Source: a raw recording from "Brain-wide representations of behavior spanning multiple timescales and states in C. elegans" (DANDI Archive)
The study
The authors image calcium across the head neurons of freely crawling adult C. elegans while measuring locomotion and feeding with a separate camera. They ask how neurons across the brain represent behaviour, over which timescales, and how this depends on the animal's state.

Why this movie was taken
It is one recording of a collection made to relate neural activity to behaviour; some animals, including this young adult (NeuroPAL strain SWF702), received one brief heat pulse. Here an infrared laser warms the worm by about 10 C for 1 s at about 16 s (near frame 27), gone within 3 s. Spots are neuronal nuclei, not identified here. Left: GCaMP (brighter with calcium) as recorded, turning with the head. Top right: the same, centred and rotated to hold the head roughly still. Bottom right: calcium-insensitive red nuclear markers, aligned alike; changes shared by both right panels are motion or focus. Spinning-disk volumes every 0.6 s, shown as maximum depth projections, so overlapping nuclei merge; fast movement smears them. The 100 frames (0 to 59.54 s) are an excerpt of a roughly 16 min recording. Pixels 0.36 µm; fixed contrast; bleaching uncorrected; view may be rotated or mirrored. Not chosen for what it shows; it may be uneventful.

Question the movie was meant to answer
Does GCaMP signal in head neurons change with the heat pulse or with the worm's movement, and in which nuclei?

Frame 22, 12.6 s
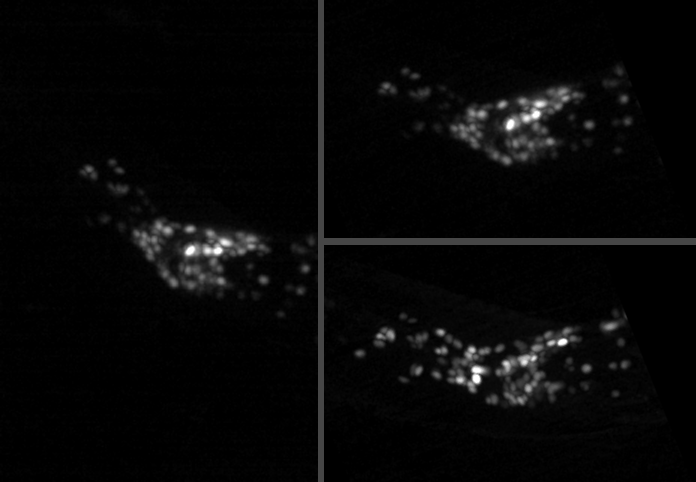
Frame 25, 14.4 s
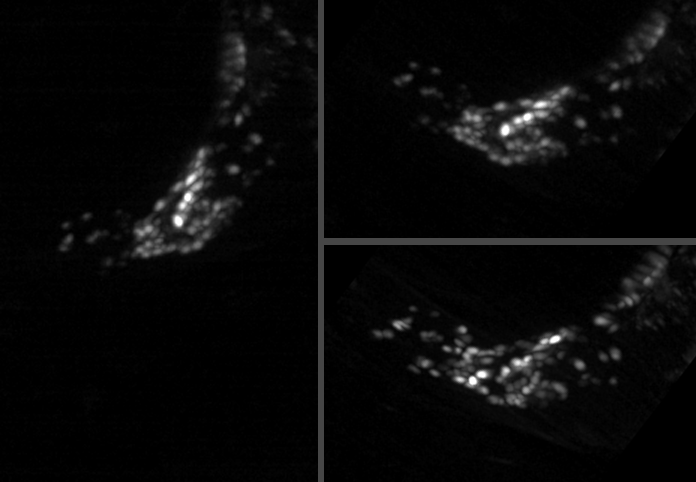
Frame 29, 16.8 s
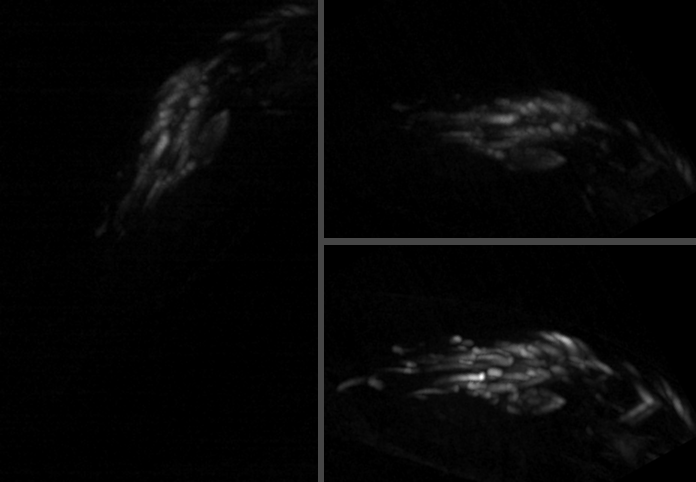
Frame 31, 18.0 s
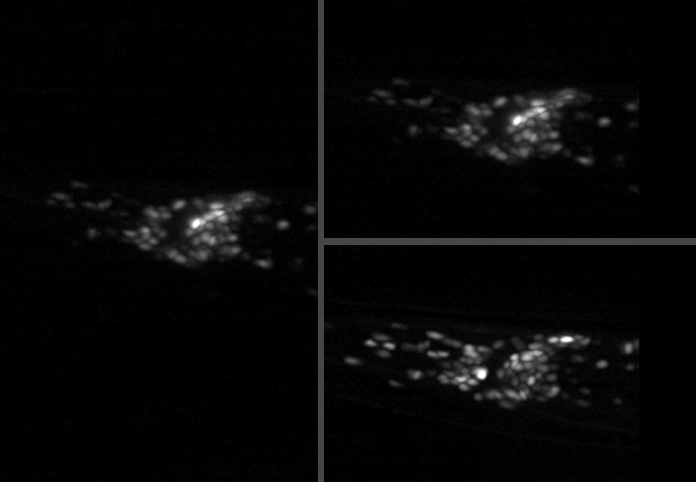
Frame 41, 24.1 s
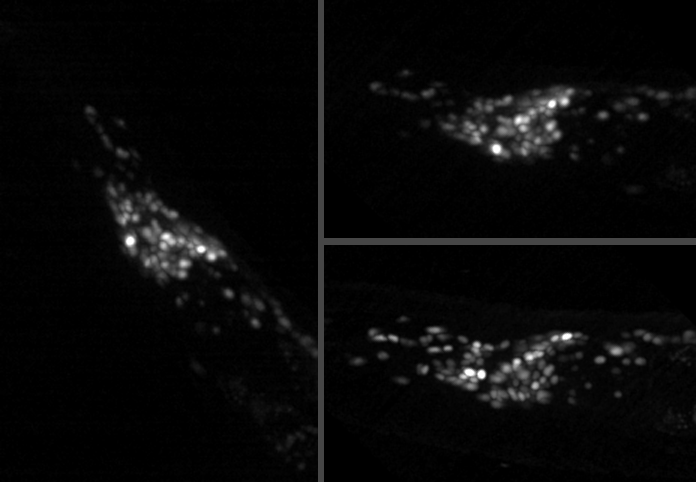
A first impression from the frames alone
Head-wide GCaMP loss at the heat pulse that red does not share, mostly recovered within one volume. Frames (note measurements): at 16.8 s GCaMP falls by nearly half while red falls about 11 percent. By 17.4 s most brightness is back, but GCaMP stays about 10 percent low relative to red in sharp volumes for two seconds or so. Shared blur cannot give that difference. Established: fluorescent proteins dim when warmed, and sensor calcium affinity can depend on temperature. Inference: direct warming of the sensor hides or mimics neural responses for the first seconds. The size of the transient drop leaves room for an added effect such as an affinity shift, or motion loss that differs between channels. Its decay might serve as a local thermometer.

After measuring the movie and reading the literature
Heat pulse briefly dims worm calcium sensor head-wide
Around a brief laser heat pulse, the green calcium signal summed over the head dropped by about 28 to 43 percent relative to the red reference for one or two image volumes in all four heated worms, and no comparable sudden drop occurred in two unheated worms; heat acting on the sensor is the likeliest cause but was not tested.

What could not be tested comes first. No heated GFP worm, paralysed worm or raw slice series was available, so the cause is inferred. Heat and the escape jerk coincide in all four heated worms.

What is seen: at 16.8 s GCaMP over red-labelled nuclei falls to 0.43 of baseline and red to 0.73, a ratio of 0.59; summed over the head the figures are 0.56 and 0.90. The preceding volume is normal and the following one reads 0.88. The same drop occurs in 4 of 4 heated worms (minima 0.59, 0.57, 0.71, 0.72), each the largest step of its movie, and in 0 of 2 unheated worms, although those wander down to 0.85 slowly.

Motion is a poor explanation. In ten smeared unheated frames the ratio stays at 0.93-1.10, while heated frames of similar sharpness read 0.72-0.76. One unheated jerk approaches the main frame's smear and keeps 0.97. None matches the worst heated frame. In-plane blur raises the ratio. Maximum projection can mix depths and hides slice timing, and smear in it is slice-to-slice shear; the same projection of unheated worms gives no such drop, so projection alone is unlikely. The clip is a 60 s excerpt, which limits the baseline.

The loss covers most of the head but unevenly: 4 of 5 bins in the main frame, with the front bin at 0.90. Single nuclei could not be followed reliably, so 'all nuclei' is not shown.

I infer direct action of heat on the sensor, at 65 percent. Against it, the loss is larger than ordinary protein dimming predicts, and purified GCaMP6f binds calcium more tightly when warm (PMC5138832), which argues against the reader's affinity shift; the worm carries GCaMP7f. A thermal lens, reported for GCaMP8f cultures (PMC13557455), should dim red as well unless focus differs by colour. A true calcium or pH fall remains possible. The roughly 10 percent tail is weak: similar dips occur elsewhere in the main clip, and in two worms the ratio stays near 0.9 well after cooling.

The record does not mention dimming; the Cell paper could not be opened. The nearest paper opened is PMC13557455. What is left as new is a green loss exceeding red in crawling worms, n = 4. For these four recordings, the first one to three volumes around the pulse should not be read as neural activity, and dividing by red does not repair them.

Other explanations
(1) Thermal lens or colour-dependent defocus, about 15 percent. For: infrared-heated GCaMP8f cultures show an abrupt fluorescence loss attributed to it (PMC13557455). Against: it should dim red too, yet red is 0.94 and 0.91 when the ratio is 0.71-0.72 (rec_16049371 frame 29, rec_16049376 frame 30). Chromatic difference untested. (2) True calcium or pH change in many neurons, about 10 percent. For: ratio stays near 0.9 for many seconds in rec_16049371 and rec_16049376; the per-region losses are uneven. Against: main goes 0.59 to 0.88 in 0.6 s, fast for a nuclear sensor (inference). (3) Unequal motion loss, about 5 percent. For: jerk and pulse coincide in 4 of 4 worms; only one unheated frame matches main's smear and none matches rec_16049370. Against: ten smeared unheated frames keep 0.93-1.10; synthetic in-plane blur raises the ratio in all six movies, though it does not mimic slice-to-slice shear. (4) Registration, clipping, bleaching, other: about 5 percent. The raw left panel shows the dimming, and it recovers.

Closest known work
Nearest: PMC13557455 (opened, passages): infrared pulses on GCaMP8f neurons cause a sharp fluorescence decrease, attributed to thermal lensing; peaks within 1 s are discarded. Same: infrared heating, abrupt green loss, early data unsafe. Differs: cultured neurons, no simultaneous red reference. Left as new: only that the loss here exceeds the red loss, in 4 of 4 crawling worms. PMC5142811 (opened, passages): C. elegans nuclear G-GECO1.1/DsRed2 with a 1440 nm laser, 23 to 33 C; no head-wide dimming mentioned in the passages read. PMC5138832 (opened, passages): GCaMP6f affinity and kinetics against temperature; absolute brightness against temperature not found there. PMC11609584 (opened, passages): review, fluorescent proteins as genetically encoded thermometers. PMC13277833 (opened, passages): later aversive-state work, no dimming in the passages read. PMC10957993, PMC4243560, PMC3586699 (opened, passages): nothing on GCaMP thermal dimming.

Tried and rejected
Per-nucleus matching by optical flow was unreliable: few nuclei matched and controls scattered. In rec_16049371 frame 29, 11 of 11 matched nuclei (of 39) dimmed, median G/R 0.62, brighter ones more (rho -0.73, p 0.011); an unheated smeared pair gave rho -0.71 (n 7), so this may be regression to the mean and is not used. Other heated pairs were mixed (rec_16049376 frame 31: 0.80, 58 percent of 19 below 1; main frame 31: 1.35, n 9; rec_16049370 frame 32: 1.03, n 12). So dependence on starting brightness is undecided. Slice timing cannot be tested in depth projections. Five-bin ratios are too noisy (CV 0.04-0.28) to map recovery. No thermometer decay fit: two or three points per worm on a drifting baseline.

